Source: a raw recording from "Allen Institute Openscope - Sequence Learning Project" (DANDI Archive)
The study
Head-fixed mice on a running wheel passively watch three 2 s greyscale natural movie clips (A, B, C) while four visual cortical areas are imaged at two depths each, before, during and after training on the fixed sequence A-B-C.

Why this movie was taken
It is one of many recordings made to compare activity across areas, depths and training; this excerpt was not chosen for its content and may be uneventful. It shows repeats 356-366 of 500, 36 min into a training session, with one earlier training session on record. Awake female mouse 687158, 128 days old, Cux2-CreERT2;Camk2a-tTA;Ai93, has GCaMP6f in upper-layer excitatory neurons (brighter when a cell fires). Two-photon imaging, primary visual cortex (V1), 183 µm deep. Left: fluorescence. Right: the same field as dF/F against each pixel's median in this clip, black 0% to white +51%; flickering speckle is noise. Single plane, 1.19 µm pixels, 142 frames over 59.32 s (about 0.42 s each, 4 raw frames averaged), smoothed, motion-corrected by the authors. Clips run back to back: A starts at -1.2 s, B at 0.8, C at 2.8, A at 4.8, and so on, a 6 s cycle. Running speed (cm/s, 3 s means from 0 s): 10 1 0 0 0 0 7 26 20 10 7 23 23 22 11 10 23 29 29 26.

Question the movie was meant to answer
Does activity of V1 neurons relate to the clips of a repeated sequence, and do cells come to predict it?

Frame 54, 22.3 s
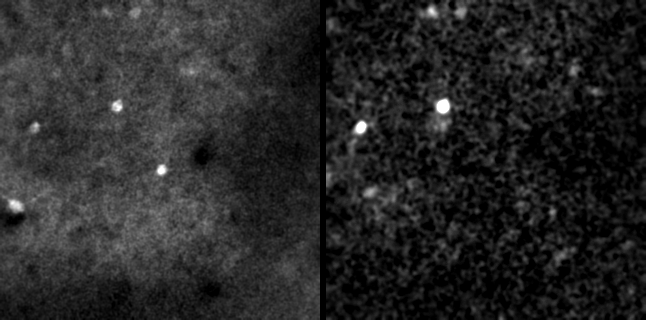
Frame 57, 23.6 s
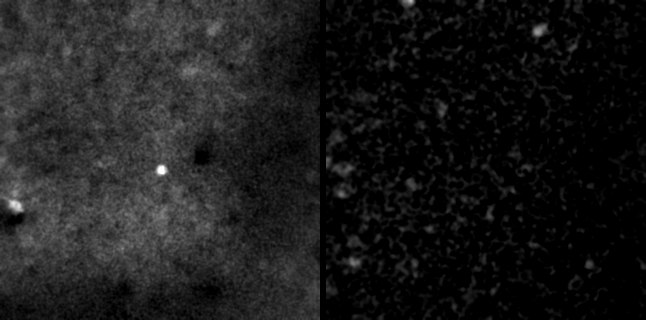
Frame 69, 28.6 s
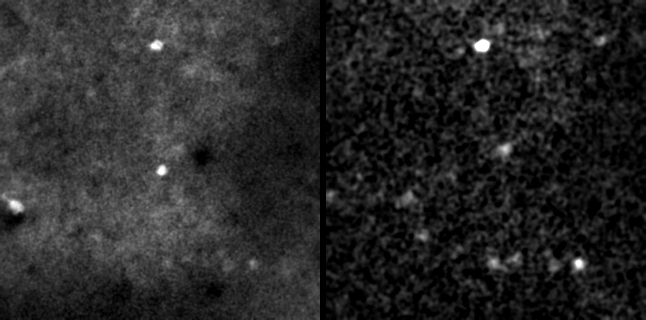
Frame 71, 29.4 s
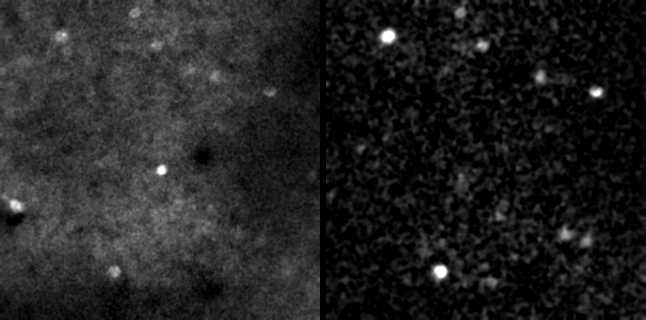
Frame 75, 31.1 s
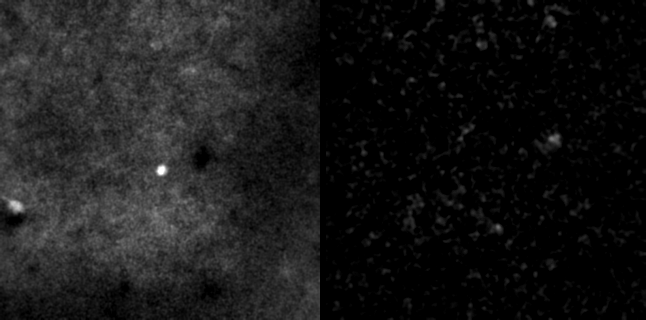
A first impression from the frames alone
A late-C soma fires only when late C coincides with fast running. The notes place this soma at the end of C at 22.3, 34.5, 40.4, 52.6 and 58.5 s. Set against the 3 s running means, these are exactly the five late-C windows at 22 cm/s or more (26, 23, 22, 29, 26). It stays dark in the other five: three at 0-1 cm/s (about 4.5, 10.5, 16.5 s) and the two at about 10 cm/s (28.6 and 46.3 s), when other late-C cells fire strongly and shared signal is high. The summary credits running's return or slow drift. The two skips after running returned argue against drift alone and suggest a cell needing both an image and a high running state. In other work locomotion changes gain in V1, and some V1 cells combine running and visual signals. Here the gate looks nearly all-or-none and specific to this cell. The comparison was chosen after seeing the data, with ten trials and coarse speed bins.

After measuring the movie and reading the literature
Late-clip cell does not need fast running
A mouse visual-cortex cell that answered the end of one film clip only in the five fastest-running of ten repeats answered the same moment in 10 of 18 showings on two other days while the mouse was almost still, so fast running is not required, although running may still help.

The first reader saw a layer 2/3 neuron in V1 that fires at the end of clip C only during fast running, and read it as a near all-or-none gate specific to this cell. The decisive test, response against speed, pupil and gaze over all 500 repeats, cannot be run on these files.

The observation holds. The soma rises 30-60% in five of ten late-C windows and at most 6% in the other five. The hits are the five windows at 22-29 cm/s; the misses are at 0-1 or 10 cm/s. Lateral movement and local image quality are alike in hits and misses. The comparison was chosen after seeing the data, and amplitude does not follow speed among hits.

The requirement for running does not hold. The mouse was filmed the day before and three days later, at 0-1 cm/s. In both movies the late-C response map peaks within 1.5 px of where this soma should be, and none of 400 random places responds as strongly. The cell answered 3 of 8 C clips in random order (57-74%) and 7 of 10 in the earlier ordered session, at the same 1.4-1.8 s latency, with no response to A or grey and two small early-B events. In the earlier session responses were weaker: only 3 of 10 passed 20%. Fast 5 of 5 against rest 10 of 18 gives p 0.12, so a helpful effect of running is neither shown nor excluded.

The pattern is not private to the cell. Five cells split perfectly by speed in some phase, and two early-A cells follow nearly the same cycles. The last four fast cycles have similar late-C population patterns without this cell; the first does not, matching the rest cycles instead, which weakens a simple shared switch. Clip B is also state dependent when sorted by its own speed. On other days hits and misses are not a population event. The cause of success or failure is untested: running, arousal, gaze and chance all remain.

Could processing produce it? Averaging four raw frames and smoothing would not make skips that follow speed, and a single plane could lose a cell through axial movement, but tissue structure is unchanged. Cutting out one minute very plausibly could: speed and cycle are confounded over ten repeats, and the 3 s bins are coarse.

The nearest paper I opened, PMC8397750, describes V1 cells marking moments of a movie with precise time and unstable gain. PMC8967903 and PMC9481246 report diverse running tuning and state-dependent movie responses. What remains new is one more example. No paper on this dataset was found.

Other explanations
1. Strict cell-specific running gate (first reader). For: 10 of 10 cycles sorted by speed. Against: 10 of 18 responses at 0-1 cm/s on other days; 4 other cells also split perfectly in some phase. About 3%. A gate present on this day only cannot be excluded; about 8%.
For what decides hits here (alternatives, untested):
2. Graded running or arousal bias shared by several cells, about 45%. For: without this cell, late-C patterns of the last four fast cycles correlate 0.60-0.73; with the 28 s cycle about -0.1, the 46 s one -0.08 to 0.23. Against: the first fast cycle (22 s) does not match the other fast ones in late C (-0.06 to -0.01) but the rest cycles (0.35 to 0.57), and joins them only in early A (0.24 to 0.58). Hit/miss population split p 0.03 here, 0.47 and 0.12 in the other movies, uncorrected.
3. Gaze change linked to running, about 25%. For: other cells fire in the skipped cycles. Against: no eye data.
4. Random failure aligned by chance, about 25%. For: failures at rest. Against: other cells share the cycles.
5. Focus or motion: about 2%. 
6. Wrong cell across days: about 3% (a check against).
7. Learned prediction: about 2%; responds in random order and in the first training session.

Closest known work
Nearest, PMC8397750 (opened in passages): V1 excitatory cells answer a repeated natural movie in short episodes, precise in time but unstable in gain across weeks, with high trial-to-trial variability. Same: fixed latency over three sessions with variable size and failures. Differs: 30 s movie, weeks, no running split; it leaves the role of behaviour open. 
PMC8967903 (opened in passages): Allen data with Cux2 layer 2/3; positive, negative and non-monotonic speed tuning, better reliability when running. Differs: averaged tuning, not one movie moment.
PMC9481246 (opened in passages): similarity of V1 population responses to movie repeats falls when running or pupil changes. Differs: Neuropixels, long movies.
PMC10506534 (abstract from search only): saccade-responsive cells; a lead for the gaze rival.
Left as new: only one further example cell, in short clips.

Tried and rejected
- Motion, focus, repeated frames, saturation as causes of the skips: no difference between hits and misses. Neuropil: annulus removed, peaks remain.
- Hit/miss ensemble on other days: not significant. 
- Preceding clip as gate in random order: hits follow A, A, B; misses grey, C, A, grey, A; no rule.
- Earlier statement that clip B is unaffected by speed: narrowed. Sorted by speed during B, population similarity is fast-fast 0.80, slow-slow 0.34, fast-slow 0.44, moving-rest 0.03, so B depends on state too. My a check labels used late-C speed.
- Circular-shift test in this movie gives p 0.08, weak because shifts by whole 6 s cycles reproduce the locking.
- Companion cells in other movies: weak, inconsistent, identity uncertain.
- A check printed nothing; rerun as a check.

